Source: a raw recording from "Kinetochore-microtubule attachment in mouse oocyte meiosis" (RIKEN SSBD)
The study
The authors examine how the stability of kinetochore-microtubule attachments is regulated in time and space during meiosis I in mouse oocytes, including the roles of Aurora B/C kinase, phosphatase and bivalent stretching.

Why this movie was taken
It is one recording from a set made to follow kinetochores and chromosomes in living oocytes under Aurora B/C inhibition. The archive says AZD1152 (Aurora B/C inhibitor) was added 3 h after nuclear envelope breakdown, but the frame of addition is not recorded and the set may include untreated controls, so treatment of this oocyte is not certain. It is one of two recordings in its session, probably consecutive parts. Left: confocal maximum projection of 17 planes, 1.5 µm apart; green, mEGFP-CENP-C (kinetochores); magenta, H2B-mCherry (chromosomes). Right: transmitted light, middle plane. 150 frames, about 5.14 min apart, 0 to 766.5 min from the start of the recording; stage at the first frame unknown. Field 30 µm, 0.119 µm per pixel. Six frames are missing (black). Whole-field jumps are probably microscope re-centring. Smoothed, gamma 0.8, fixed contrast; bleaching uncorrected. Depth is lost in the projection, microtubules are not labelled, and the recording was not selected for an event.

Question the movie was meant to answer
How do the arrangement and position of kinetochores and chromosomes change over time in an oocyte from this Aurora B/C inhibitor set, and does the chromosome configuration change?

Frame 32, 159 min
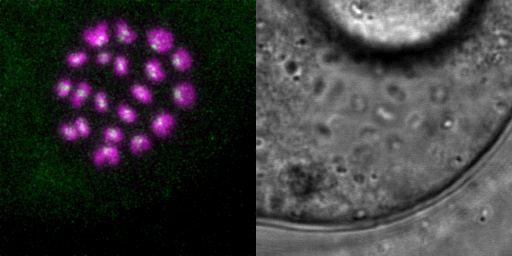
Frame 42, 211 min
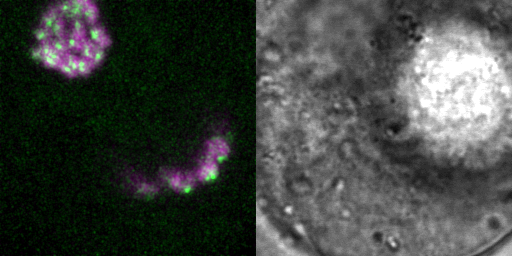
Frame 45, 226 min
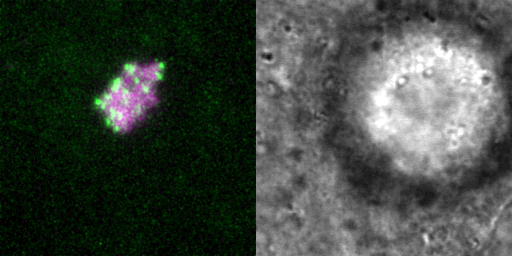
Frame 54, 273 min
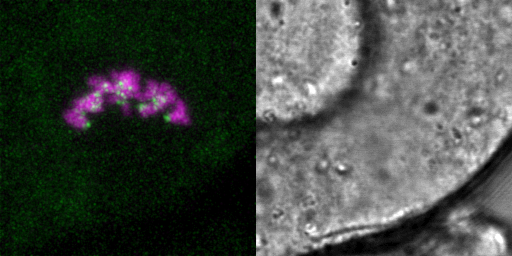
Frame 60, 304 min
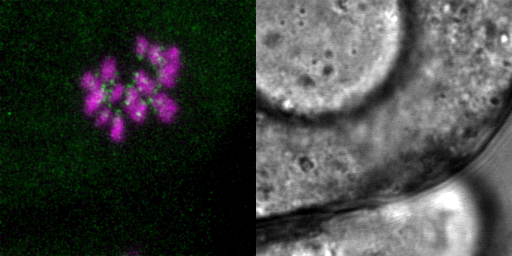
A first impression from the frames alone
Pulse of kinetochore CENP-C between the two meiotic divisions, ended by an abrupt loss. Seen: CENP-C relative to H2B more than doubles from 185 to 221 min, then falls by about 60% between 247 and 262 min while H2B holds steady. At 211-216 min both separated sets carry strong CENP-C spots, so the rise is not confined to the retained set. The fall coincides with chromosomes becoming individual again. Established: Cdk1 activity dips after anaphase I and rises again for meiosis II. Inference: CENP-C binding at kinetochores may be gated by this dip. Bleaching is too slow and would not spare the rise, but packing and depth could exaggerate both changes.

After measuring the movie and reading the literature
Kinetochore protein briefly coats whole chromosomes between divisions
In one of two mouse eggs filmed through the first division, a fluorescent kinetochore protein nearly tripled on the separated chromosomes, mostly by spreading over them rather than by brightening at kinetochores, and most of the extra signal was lost within about 15 minutes.

First, what weakens the claim. The large pulse is in one of two oocytes filmed through anaphase I; in the other (2_L17) total CENP-C rose only about 10%, declined slowly by about 40%, and its spots dimmed. No 3D stack, GFP control, envelope marker or Cdk1 test was available, and treatment is unknown.

When a mouse oocyte finishes meiosis I, its chromosomes pass almost directly into meiosis II. In the main movie, CENP-C on chromosomes relative to H2B is 0.25-0.30 up to 195 min, reaches 0.84-0.865 at 221-242 min, then falls from 0.80 to 0.33 between 247 and 262 min while H2B holds steady. One retained set carries more CENP-C (375k) than both sets did together (240-265k) and ends near half that total (127k). The first reader's numbers are right, and clipping means the rise is underestimated.

The place is different. Green appears over the chromatin as well as in spots. Away from detected spots, green per H2B rises from about 0.12 to 0.56-0.64 and returns to 0.12 by 283 min; local spot signal rises only about 1.2-1.5-fold, a lower bound. At frame 41 the coat is strong while spots are still dim, though that set is cropped. In this oocyte the event is mainly a transient coat, with a smaller kinetochore gain.

Could projection produce it? Not readily the total: overlap in a maximum projection loses signal, and frames 45 and 52 have similar area but 344k against 128k. Projected blur can inflate the off-spot ratio, and probably does in the compact 2_L17 peak (0.57). Bleed-through is excluded by later frames with more H2B and little green.

Two of two oocytes filmed from the germinal vesicle show a comparable coat around nuclear envelope breakdown: off-spot ratio from about 0.11 to 0.56 and 0.37, decaying to 0.12. But there the spots dim and the coat fades slowly, so a common mechanism is not shown.

Low or rising Cdk1 exposing a chromatin affinity of CENP-C would fit both; this is inference. A transient envelope or an effect of the tagged, exogenous protein remains possible.

The record and abstract do not mention this; the full paper was unavailable. The nearest paper opened, on chicken cells, links Cdk1 to tighter CENP-A binding but the passages show no coat; Repo-Man and BAF are precedents for chromatin binding at exit (abstracts only). Decisive: 3D sums in more untreated oocytes, endogenous CENP-C staining about 30 min after anaphase I, a GFP control, and timed Cdk1 inhibition.

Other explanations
1. Packing, overlap, blur or projection only (about 15%). For: the peak coincides with the smallest area (2,484-3,390 px); depth is lost. Against: overlap in a maximum projection hides signal rather than adding it; frames 45 (area 3,103) and 52 (3,254) have nearly equal area but 344k against 128k; simulated packing of metaphase I kinetochores gives only about 91-110k (patches cut at 6 px, so a test of totals, not haze). It could explain much of the 2_L17 frame-48 peak.

2. Kinetochore-only recruitment, as first written (about 10%). For: spots are brighter and often clipped, so their gain is underestimated. Against: from frame 52 to 45 the 90th percentile rises 2.1-fold but the 10th about 6-fold; the coat is up at frame 41 before spots brighten.

3. Brief nuclear envelope formation importing the pool (about 10%). For: dense chromatin at that time; Aurora inhibition might favour it (inference). Against: no visible nucleus or decondensation. No envelope marker, so not excluded.

4. Bleed-through, laser or focus change (under 5%). Frame 150 has more H2B (769k) but only 75k green, and H2B does not jump with green.

5. Overexpression or tag effect: real movement that endogenous CENP-C may not show, perhaps 35%, compatible with the best explanation and untestable here.

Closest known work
Nearest opened: PMC8942963 (passages). Chicken DT40 FRAP; CENP-C is mobile in interphase and immobile in mitosis, and Cdk1 phosphorylation helps it bind CENP-A nucleosomes. Same: CENP-C binding depends on cell-cycle stage and Cdk1. Different: mitotic cells, no coating or pulse in the passages read; it would, if anything, predict weaker CENP-A binding at low Cdk1. Left as new: a transient chromatin-wide CENP-C signal between meiosis I and II (one clear oocyte) and around envelope breakdown (two oocytes).

PMC3531500 (opened, a check, passages): Drosophila male meiosis; CID falls between meiosis I and II, and a heading says centromeric CAL1 and CENP-C decrease as meiosis progresses. Same stage; different organism and sex, no transient rise in the passages.

PMC10721191 (opened, a check, passages): Drosophila oocytes; CENP-C exchanges in prophase I; ectopic CID on non-centromeric chromatin when expressed in prophase. Different protein and stage for the ectopic signal.

PMC13679647 (opened, a check, passages): mouse oocytes, exogenous CENP-C and age-related loss; no between-division rise in the passages.

PMC3480639 (abstract only): Repo-Man moves onto bulk chromatin in anaphase after dephosphorylation; same general kind, different protein and cells.

PMC7438335 (abstract only): BAF rebinds chromatin at mitotic exit after dephosphorylation; same kind, different protein.

PMC4418673 (abstract only): mouse oocytes enter meiosis II without an interphase.

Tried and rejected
- Kinetochore-only account: rejected as the main part by off-spot ratios and percentiles, with spot clipping as a caveat.
- Repeat of the large pulse in 2_L17: failed.
- Depletion of the cytoplasmic pool: off-chromosome green drifts up, not down (about 7 to 12), but depends on field position; no support, uninformative.
- Packing simulation: totals informative; low percentiles not, because patches were truncated.
- Sparse spot-plus-chromatin decomposition returned no output; not used.
- Grey-opening haze split: haze 96-111k for both sets before, 242-287k for one set at frames 44-49, 77k at 52. Its 'spotlike' part falls at the peak (65-103k for one set, against 127-163k for both before, i.e. about 63-82k per set) because packed spots count as haze; geometry-sensitive, secondary.
- Frames 42-43 summed over all objects mix both sets, partly cropped; single-object values used for totals.
- Last two searches, on oocyte CENP-C imaging and the Cdk1-CENP-C paper, were refused, so the literature check is incomplete.

